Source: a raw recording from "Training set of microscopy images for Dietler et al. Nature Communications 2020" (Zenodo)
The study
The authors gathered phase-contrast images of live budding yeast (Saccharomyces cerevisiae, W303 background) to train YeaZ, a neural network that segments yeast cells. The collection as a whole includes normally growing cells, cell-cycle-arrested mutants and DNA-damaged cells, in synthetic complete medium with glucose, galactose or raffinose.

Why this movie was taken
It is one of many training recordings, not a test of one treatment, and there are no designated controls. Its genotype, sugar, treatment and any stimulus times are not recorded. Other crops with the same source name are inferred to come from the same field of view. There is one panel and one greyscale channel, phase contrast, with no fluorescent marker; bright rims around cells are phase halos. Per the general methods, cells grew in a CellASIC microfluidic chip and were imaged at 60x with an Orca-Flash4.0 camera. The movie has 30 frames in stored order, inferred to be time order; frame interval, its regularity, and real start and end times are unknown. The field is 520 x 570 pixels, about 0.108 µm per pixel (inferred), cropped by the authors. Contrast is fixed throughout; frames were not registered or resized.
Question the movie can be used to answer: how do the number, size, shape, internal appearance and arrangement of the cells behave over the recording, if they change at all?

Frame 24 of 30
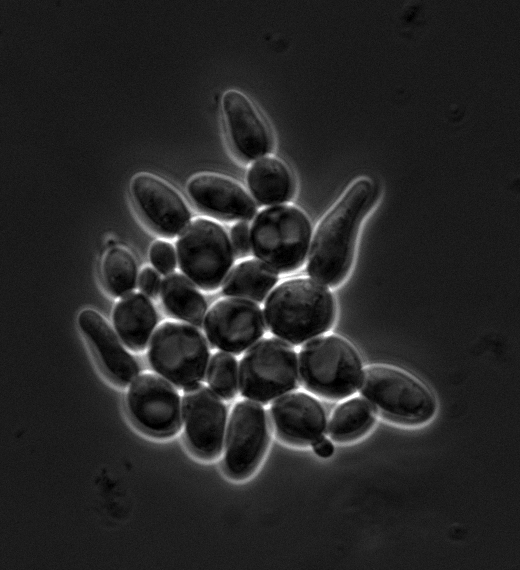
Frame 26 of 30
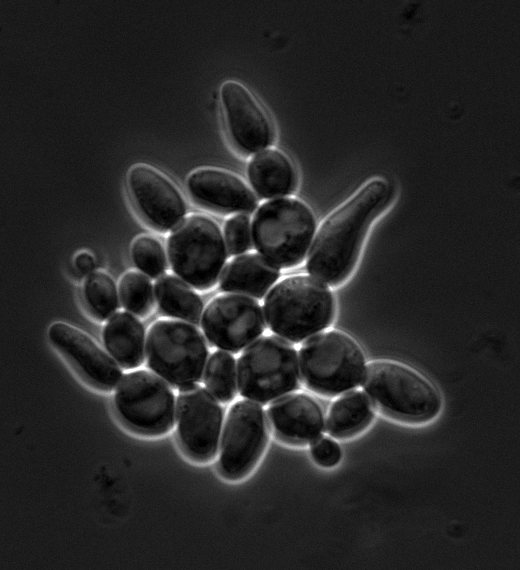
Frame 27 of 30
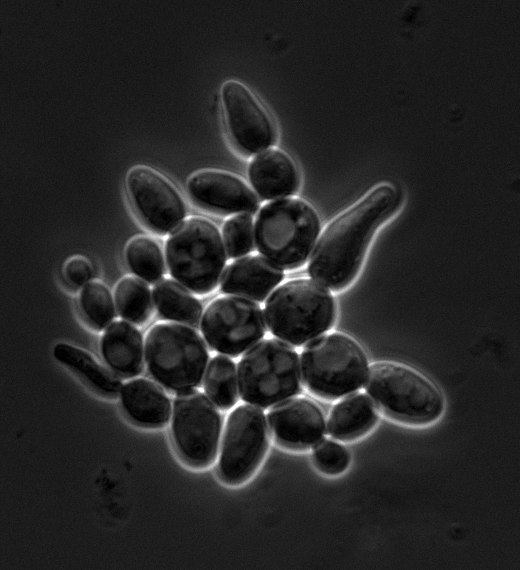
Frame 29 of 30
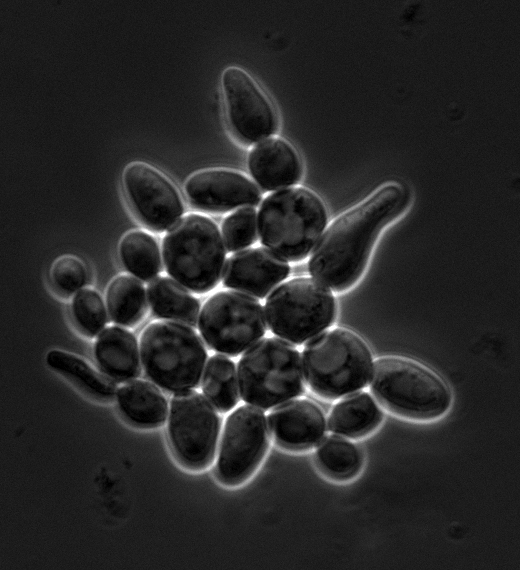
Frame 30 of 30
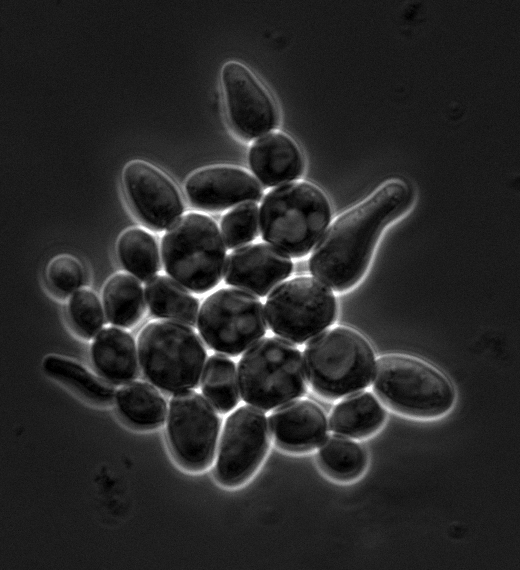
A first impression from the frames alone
A mother and its bud lose volume together within one frame interval and never recover. Seen: from frame 26 to 27 the mother goes from a broad cell with a pale compartment to a small, uniformly dark one, its bud thins and darkens in the same step, and both stay that way to frame 30. Touching neighbours keep their size. Established: yeast walls are stretched by turgor and recoil when it is lost. Inference: mother and bud probably shared cytoplasm about 15 frames after the bud appeared, so one membrane or wall failure drained both. A coincidental double death or a local stress is less likely. The pair turns dense and not ghost-like, so contents were concentrated rather than emptied.

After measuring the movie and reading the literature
A yeast mother and its bud collapse together
In one of one mother-bud pair seen to collapse, the mother lost about a third of its outline area while its long bud became narrower, shorter and darker within the same frame interval; this looks like death, but neither death nor a shared interior was tested.

Two tests that the interpretation needs cannot be run here: a viability dye, to show death, and a membrane or septum marker, to show that mother and bud shared cytoplasm. The count is one pair.

What is seen is clear for the mother. Between frames 26 and 27 its projected area drops 28-32% with fixed thresholds, 34% with a polar edge, 35% in an automatic screen and 40% with a fitted contour. Its pale compartment disappears and it does not recover by frame 30. Its bud changes in the same interval: it narrows by about 20% at tip and base, shortens from 84 to 72 pixels and darkens. The bud's area loss is less secure. Fixed thresholds give only 4-19%, because they leave out its pale flank at frame 26, and the automatic mid-bud ridge width shows no change. Three neighbours grow in the same step. Background and stage are steady, so handling of the images could alter the size of the loss but not create it.

The screen of 657 linked steps found no other persistent, previously stable drop inside the colony. It is noisy, and blind to elongated cells, so this supports rather than proves that the event is isolated.

The best explanation is death with loss of membrane integrity and recoil of the stretched wall. W303 cells shrink about 27% when they take up propidium iodide, and one cell in the second crop shrinks 32% in one frame. The mother had enlarged about 5% per frame since frame 22, so part of its loss is from an enlarged state; measured from frame 22 it is 10-26%.

Why both changed together is open. Shared cytoplasm is the simplest account, and the bud was still lengthening. But the neck shows no readable septum, the mother's renewed growth coincided with a neighbour's, and other cells were already budding again, so this pair may have divided. Failure at the septum or a local stress would then be needed. The frame interval is unknown, so 'together' means within one interval.

The joint collapse was seen in 0 of 1 other movie opened. The source paper does not describe it in the passages read; its figures were unavailable. The nearest paper, PMC8689514, already establishes shrinkage at death in this strain. What remains new is only that one attached bud changed with its mother. This is one example of a known kind of death.

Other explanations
1. Pair already divided; failure at the common septum during wall digestion opened both (about 25%). For: growth pattern and age about 15 frames. Against: no rupture seen; not found in what I read. 2. Shared local stress on two separate cells (about 15%). For: colony edge. Against: three touching or nearby neighbours grew. 3. Independent deaths in one interval (below 5%). Against: no other in-colony cell passed the persistent-drop screen, though that screen misses elongated cells. 4. Reversible water loss, e.g. osmotic (about 5%). Against: neighbours unaffected, no recovery in 4 frames (3 intervals). 5. Image artefact (below 1%): background and stage steady. 'Contents concentrated, not emptied' is not established: grey level depends on thickness and halo, and the mother brightens again.

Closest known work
Nearest: PMC8689514 (opened). Same: W303, phase contrast, abrupt area loss at death (24.8% with phloxine B, 27.2% with propidium iodide). Differs: stationary-phase cells on agarose, no mother-bud pairs analysed; also reports bursting in complex medium. Left as new: only that one attached bud changed in the same frame interval. PMC8703914 (opened): wsc1 zygotes lose integrity around budding; mating mutant, no shrinkage measurement in passages read. PMC2894943 (opened): cites that pkc1-deleted budded cells of any bud size lyse at once on loss of osmotic support; no joint timing. PMC4951512 (opened): wall digestion at separation, basis of rival 1. PMC7665014 (opened): source paper, see above. Ten searches returned no paper timing joint mother-bud shrinkage.

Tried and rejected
Could the data handling produce it? Display contrast was fixed and frames were not registered; background and jitter are steady. Projection and phase halo can change the size of the loss, not its presence: mother -28 to -40% by rule; bud -4 to -19% by fixed threshold but about -20% in width and -14% in length. Watershed labels spilled for the bud after f27 and for N2, N3 and N1 in some frames; discarded. Fitted bud contour at f26 ran into the halo; discarded. The mid-bud automatic ridge width is reported as a null and explained by a shoulder. Neck reading inconclusive. Enlargement before collapse is not specific: N1 also grows from f22 at 3%/frame. Propidium iodide, septum marker and finer sampling tests cannot be run on this file.

